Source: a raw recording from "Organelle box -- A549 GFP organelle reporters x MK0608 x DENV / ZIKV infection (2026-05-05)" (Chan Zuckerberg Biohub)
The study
Live A549 human lung adenocarcinoma cells, each well carrying one GFP organelle marker and one mCherry virus reporter, were imaged with or without dengue or Zika virus and with the antiviral MK-0608 or its solvent DMSO. With this marker the archive has uninfected DMSO, uninfected MK-0608 (30 uM) and Zika DMSO wells, 16 fields each.

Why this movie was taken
It is an uninfected, DMSO vehicle control field, not chosen for what it shows. Top left: GFP-TOMM20 (mitochondrial outer membrane), maximum projection that may not span the cells' whole depth. Top right: label-free phase, one plane. Bottom left: mCherry pAL17, a Zika translocation sensor; from general knowledge, such sensors are anchored in the endoplasmic reticulum and enter the nucleus once cut by the viral protease. Bottom right: merge, GFP green, mCherry magenta. Spinning-disk confocal, 0.353 µm per pixel. Only 4 frames, at 0, 6, 12 and 18 h after the first, so cells can move, divide or detach unseen. Contrast is fixed, gamma 0.7; the brightest parts can saturate. Bleaching, drift and focus are uncorrected. Fields of one well may overlap.

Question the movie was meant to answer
Without virus or antiviral, how do the cells, their mitochondria and the location of the sensor signal compare across 18 h?

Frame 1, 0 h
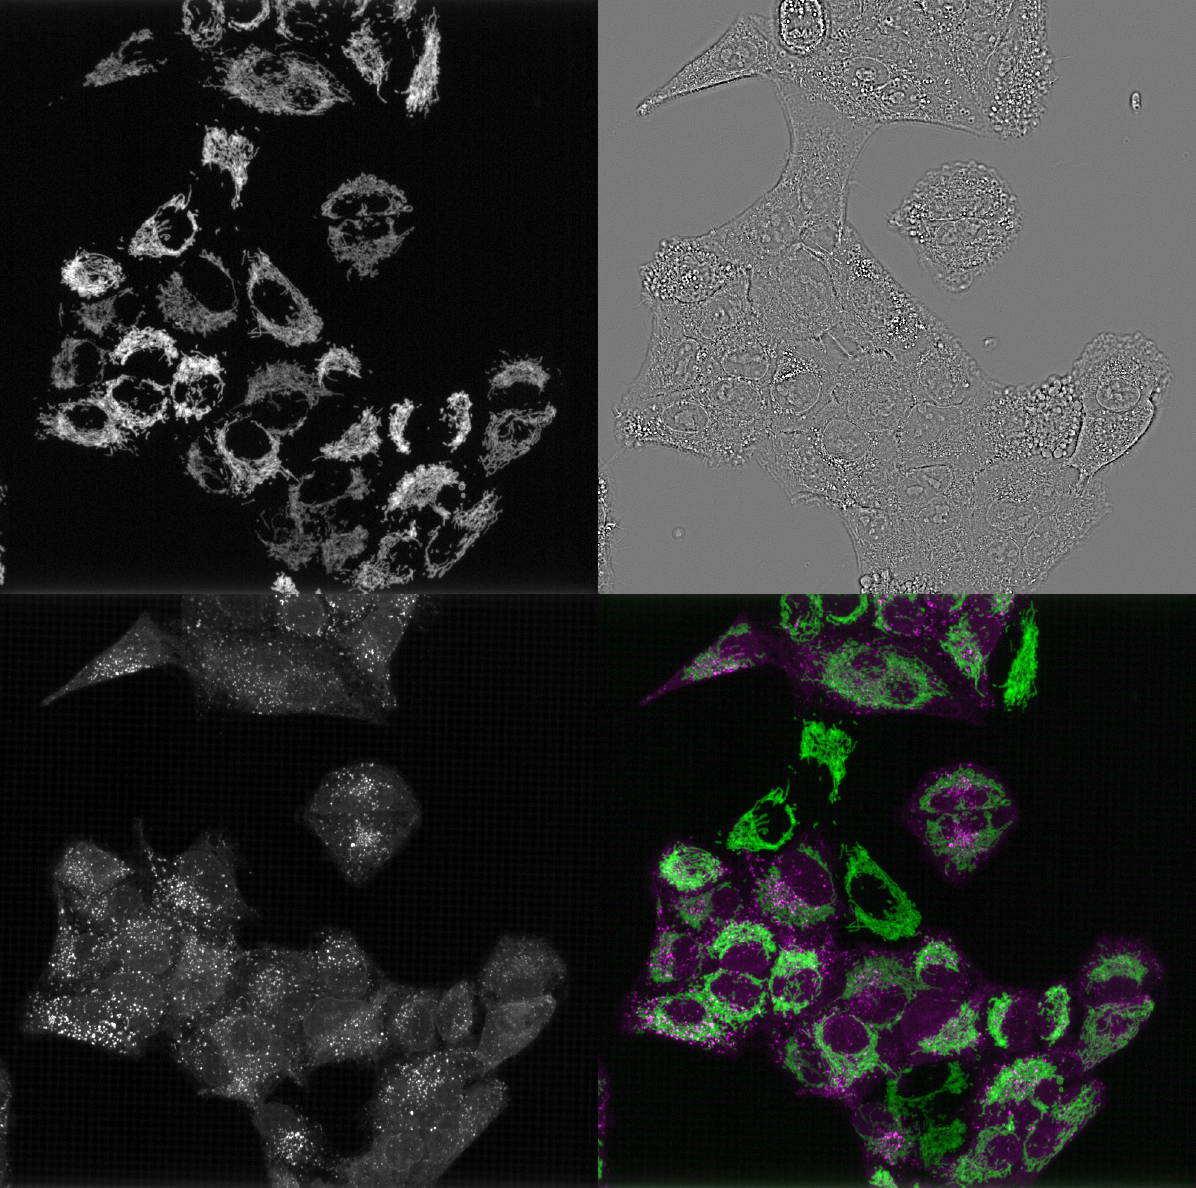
These A549 cells, a lung adenocarcinoma line of epithelial origin, grow as a cohesive island with free edges onto bare substrate. Their mitochondria, marked by GFP-TOMM20 in the outer membrane, continually fuse, divide and travel along microtubules, so network shape reports on cell health. The pAL17 sensor should stay tethered to the ER, its mCherry moving into nuclei only after Zika protease cuts it; related ER-anchored flavivirus reporters work this way (PMC9640912). With neither virus nor drug, this field tests how far growth, movement and time alone alter these readouts.

At the start most cells look healthy: they are spread and touching, with intact nuclei and mostly tubular mitochondria wrapped around the nucleus or crowded on one side. TOMM20 brightness varies between neighbours, probably reflecting unequal reporter expression. A large cell at the lower border of the upper island holds two nuclei within one mitochondrial network, so it is probably binucleate. Sensor signal is a weak haze plus bright puncta. Nuclei already show as smooth ovals about as bright as their cytoplasm (typically 0.9-fold), a protease-independent baseline. A faint rim around some fits sensor in the nuclear envelope, which is continuous with the ER. The puncta may be reporter aggregates or lysosomal mCherry. Several cells with bright mitochondria have almost no sensor, so they cannot report cleavage. An isolated pair meeting at a straight border may be sisters, while a rounded cell at the upper edge could be dividing or dying.

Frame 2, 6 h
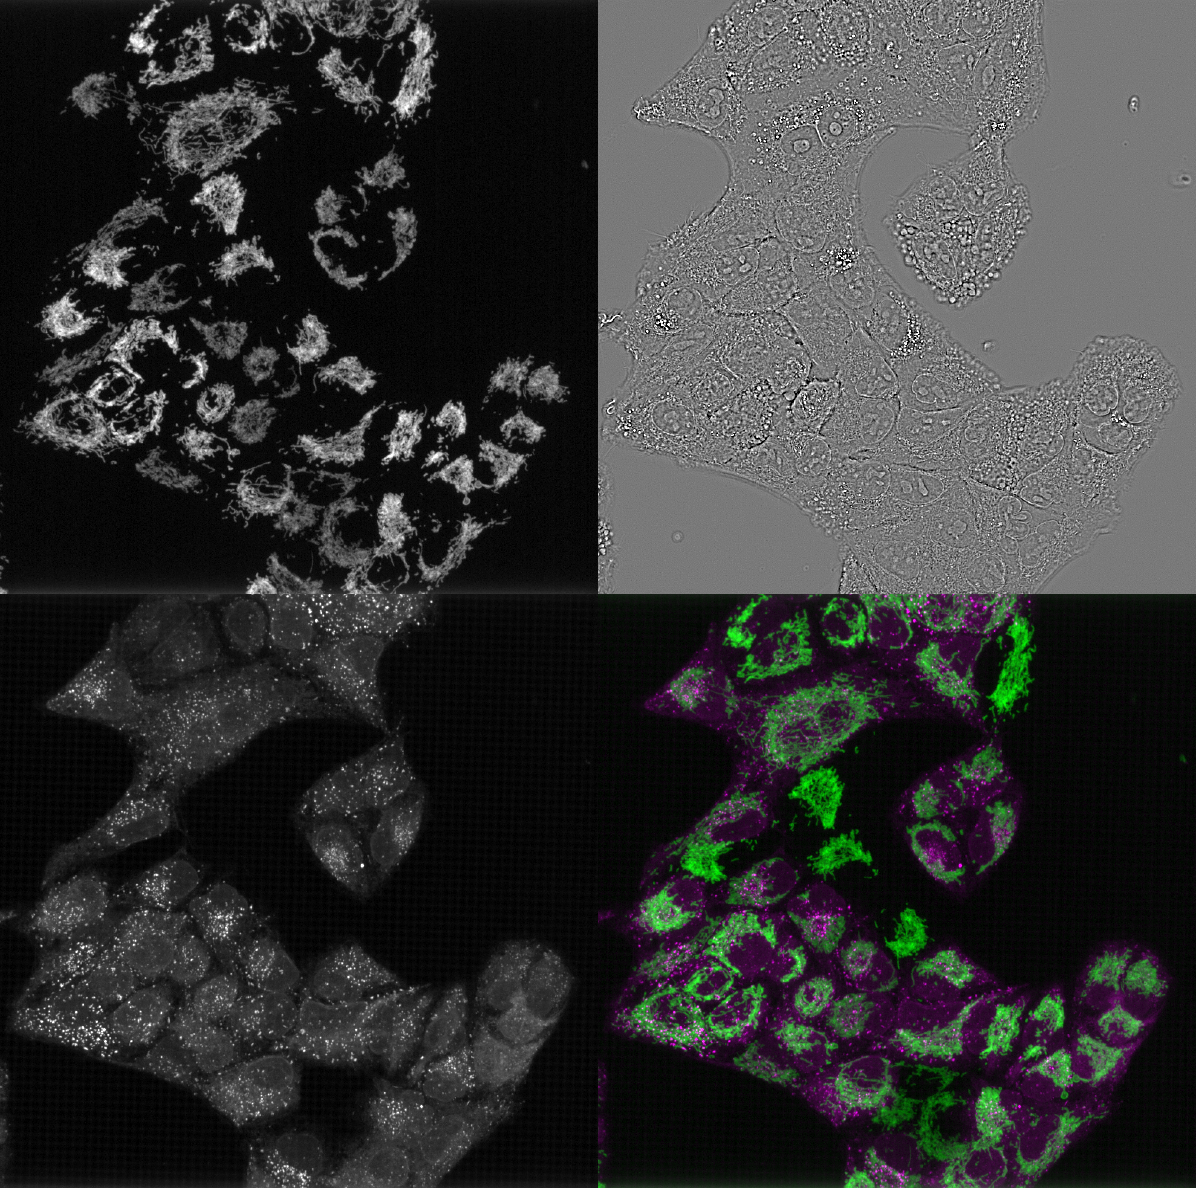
The island is proliferating and spreading, as expected of unperturbed A549 cells: it now covers about 66% of the field, against 58% at the start, and more, smaller mitochondrial territories fill it. Where two cells sat at the right-hand lobe there are several, including a close pair with separate nuclei at its tip. The isolated pair is now a cluster of probably four cells touching the upper island, so division there is likely, though incoming cells could contribute. If both divided within six hours, that would suit sisters, whose cycle lengths are closely matched in other cells (leukemia line, PMC6303304). The rounded upper-edge cell has given way to flat cells, favouring mitosis over death, though neither was seen.

The large two-nucleus cell has moved roughly 30 µm from the upper island into the bridge between islands, carrying its mitochondrial network around both nuclei. Mitochondria remain mostly tubular despite the crowding, with no general fragmentation.

Sensor puncta persist, and nuclei are still smooth ovals, mostly slightly dimmer than or equal to their cytoplasm and in a few cells brighter. The typical ratio has not changed since the start, so six hours of growth did not shift it. Without virus, this probably reflects cell thickness or a little untethered mCherry, giving a baseline that infected wells must exceed.

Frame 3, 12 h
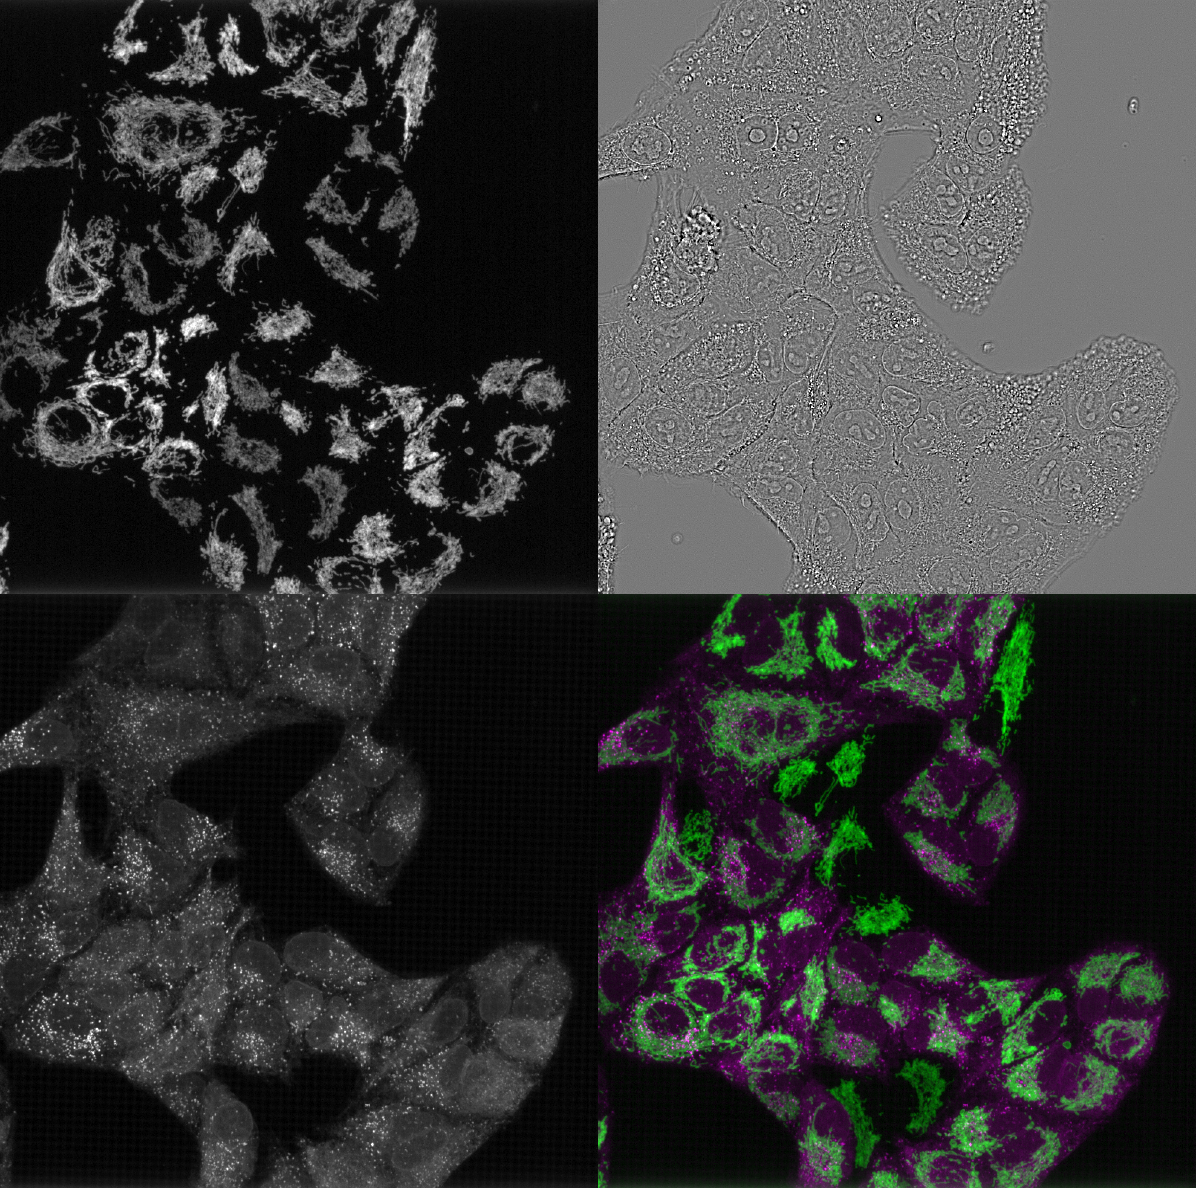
The sheet keeps growing and closing in on itself, now covering about 72% of the field: cells occupy formerly bare substrate on the left-hand side, by spreading or by arriving from outside the field, while the bridge broadens and the bay beside the small cluster narrows. In the bridge, one bright-mitochondria cell with no sensor has become an adjacent pair, both sensor-negative and with neighbouring nuclei. Division is the likely explanation, with daughters inheriting the parent's lack of expression. The small cluster still has about four mitochondrial territories, so it added few or no cells.

The large cell stays undivided, one network still wrapping both nuclei, which favours the binucleate reading although a thin line runs between them.

Near the left margin, one sensor-negative cell is rough and highly refractile, with loose, curled mitochondria. It is probably rounding, stressed or dying on its own, since neighbours keep tubular networks, merely reshaped around nuclei and along cell contacts.

Sensor remains punctate and hazy, with a faint rim around some nuclei that fits the nuclear envelope. Several nuclei still match their cytoplasm or slightly exceed it, the typical ratio staying near 0.9, with no step toward nuclear accumulation, consistent with a protease-independent baseline.

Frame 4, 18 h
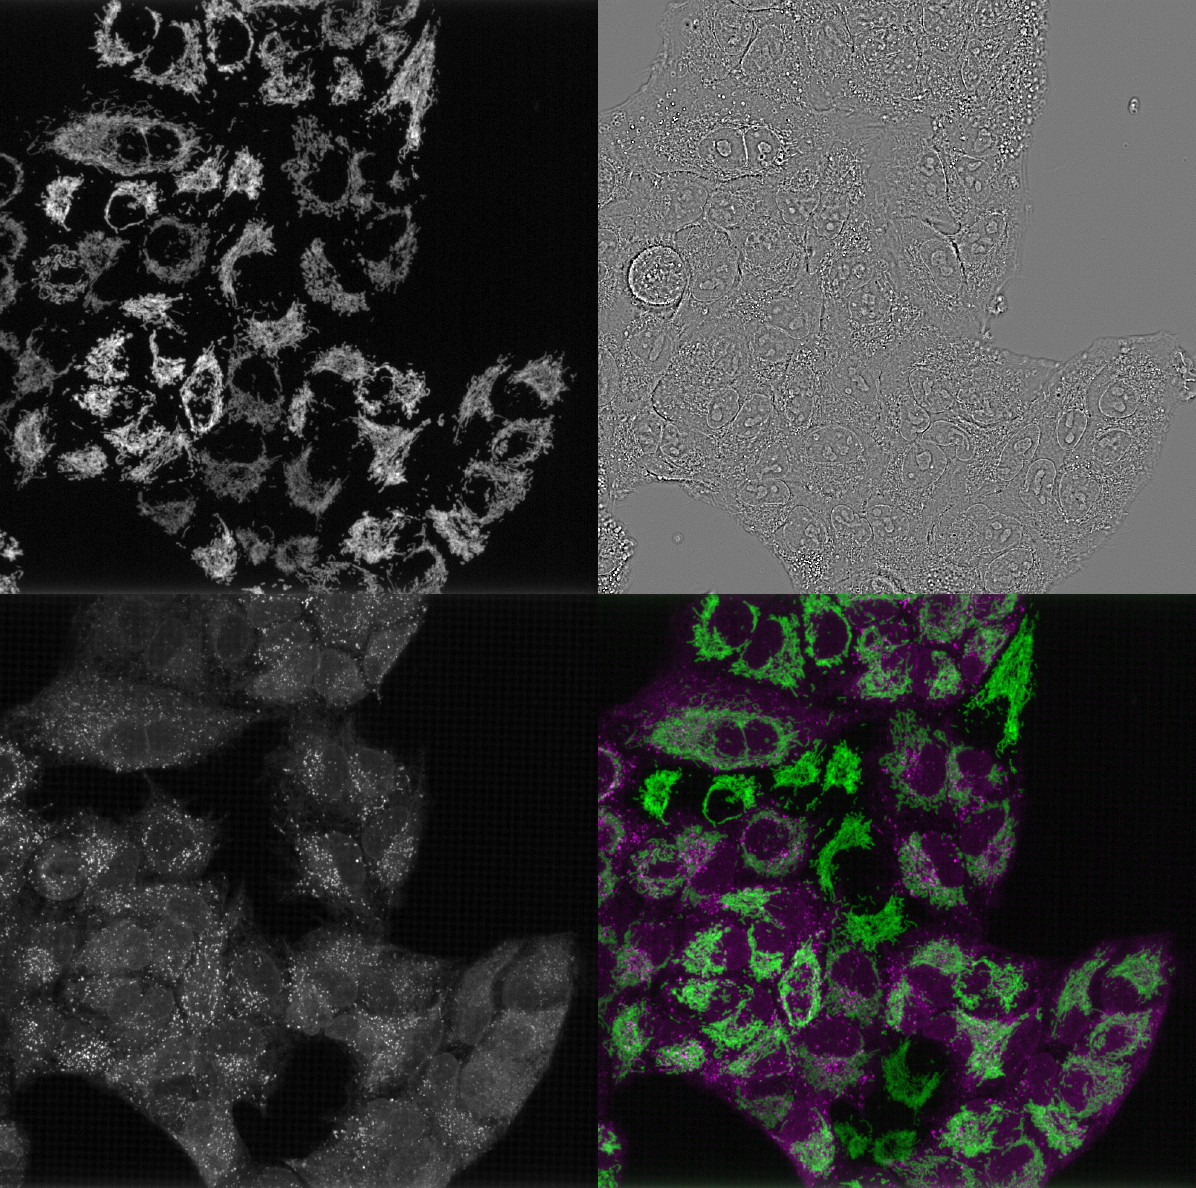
The sheet has closed its bay and covers about 77% of the field: the small cluster and the bridge have spread into each other, with cells in contact where substrate lay bare. The cluster still shows about four mitochondrial territories, so spreading probably did more than division there. The sensor-dark strip along this junction is occupied by non-expressing cells, as phase and TOMM20 show.

Proliferation continues elsewhere. Near the lower edge, a sensor-negative cell is now two smaller ones with adjacent nuclei. Two sensor-negative cells also lie near the rough cell's former position; that cell lacked sensor too, so it may have been rounding to divide rather than dying. A different, sensor-bearing cell beside them is now spherical. Its short mitochondria are pushed outward from a central zone where sensor haze is crossed by a dark bar about 4 µm thick, probably a metaphase plate excluding mCherry, so it is likely in mitosis.

The large cell remains undivided, mitochondria squeezed between its nuclei. Some bright neighbours have shorter mitochondria, perhaps after division, but most networks stay tubular. Sensor remains punctate and hazy without nuclear accumulation, the typical nucleus still being about 0.9 times its cytoplasm, so growth alone does not mimic cleavage here.

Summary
Uninfected A549 cells grow as a cohesive sheet, dividing, spreading and rearranging their contacts while each keeps a dynamic mitochondrial network. Cells cover about 58, 66, 72 and 77% of the field at 0, 6, 12 and 18 h. At 0 h they form joined islands with open edges and one isolated pair. By 6 h more, smaller mitochondrial territories fill the sheet and the pair has become about four cells touching the upper island. By 12 h the bridge between islands has widened, and at 18 h the bay beside the cluster is closed, mainly by spreading there. Probable daughter pairs appear elsewhere, although six-hour gaps hide the divisions themselves. Rounded cells at 0 and 18 h were probably mitotic, the latter with a bar resembling a metaphase plate, and the rough cell of 12 h has left no clear sign of death. TOMM20 networks stay mostly tubular, reshaped around nuclei and along contacts, with shorter mitochondria in some cells. The pAL17 sensor remains a haze with puncta. A cell with two nuclei persists through all four frames, moving from the upper island into the bridge without visibly dividing.

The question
Largely answered for this field. Cells mostly stay attached and healthy-looking, and comparing 0 with 18 h shows a denser, more continuous sheet. Mitochondria show no general fragmentation or collapse, though crowding and rounding change their shape locally. Sensor signal shows no progressive nuclear accumulation: from 0 h onward the typical nucleus is about 0.9 times as bright as its cytoplasm, with a few cells above it. In one Zika-infected field of the same experiment, many nuclei were several-fold brighter than their cytoplasm by 18 h, so the sensor can respond and this baseline is distinct. Sensor-negative cells cannot report at all. Faint rims around some nuclei fit sensor in the nuclear envelope and hence ER tethering, but no peripheral ER network is resolved and the puncta are unexplained. One field without cell tracking cannot establish variability.

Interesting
First, the large cell keeps two adjacent nuclei in one mitochondrial network at 0, 6, 12 and 18 h. It could reflect failed cytokinesis or fusion before filming. I am fairly confident of binucleation, but a thin line between the nuclei, seen from 6 h, leaves two tightly joined cells possible. Membrane and DNA dyes with imaging every few minutes would decide.

Second, sensor-dark cells with clear TOMM20 signal persist in patches, and pairs appear where single dark cells lay (bridge, 6 to 12 h; lower edge, 12 to 18 h). This suggests heritable loss or silencing of the sensor. Confidence is moderate, since parentage was not seen. Lineage tracking, sorting dark cells and measuring transgene copies and mRNA would test it.

Third, round refractile globules line some free edges and come and go. They are prominent on the small cluster at 6 and 12 h and sparse there at 18 h. On the upper island's persistently free edge they are abundant at 0 h, sparse at 6 h and abundant again at 12 and 18 h, so joining the sheet does not by itself explain their loss. They could be blebs or large vesicles linked to edge tension or uptake. Confidence in function is low. Membrane dye, fluorescent dextran and myosin inhibition would separate these.

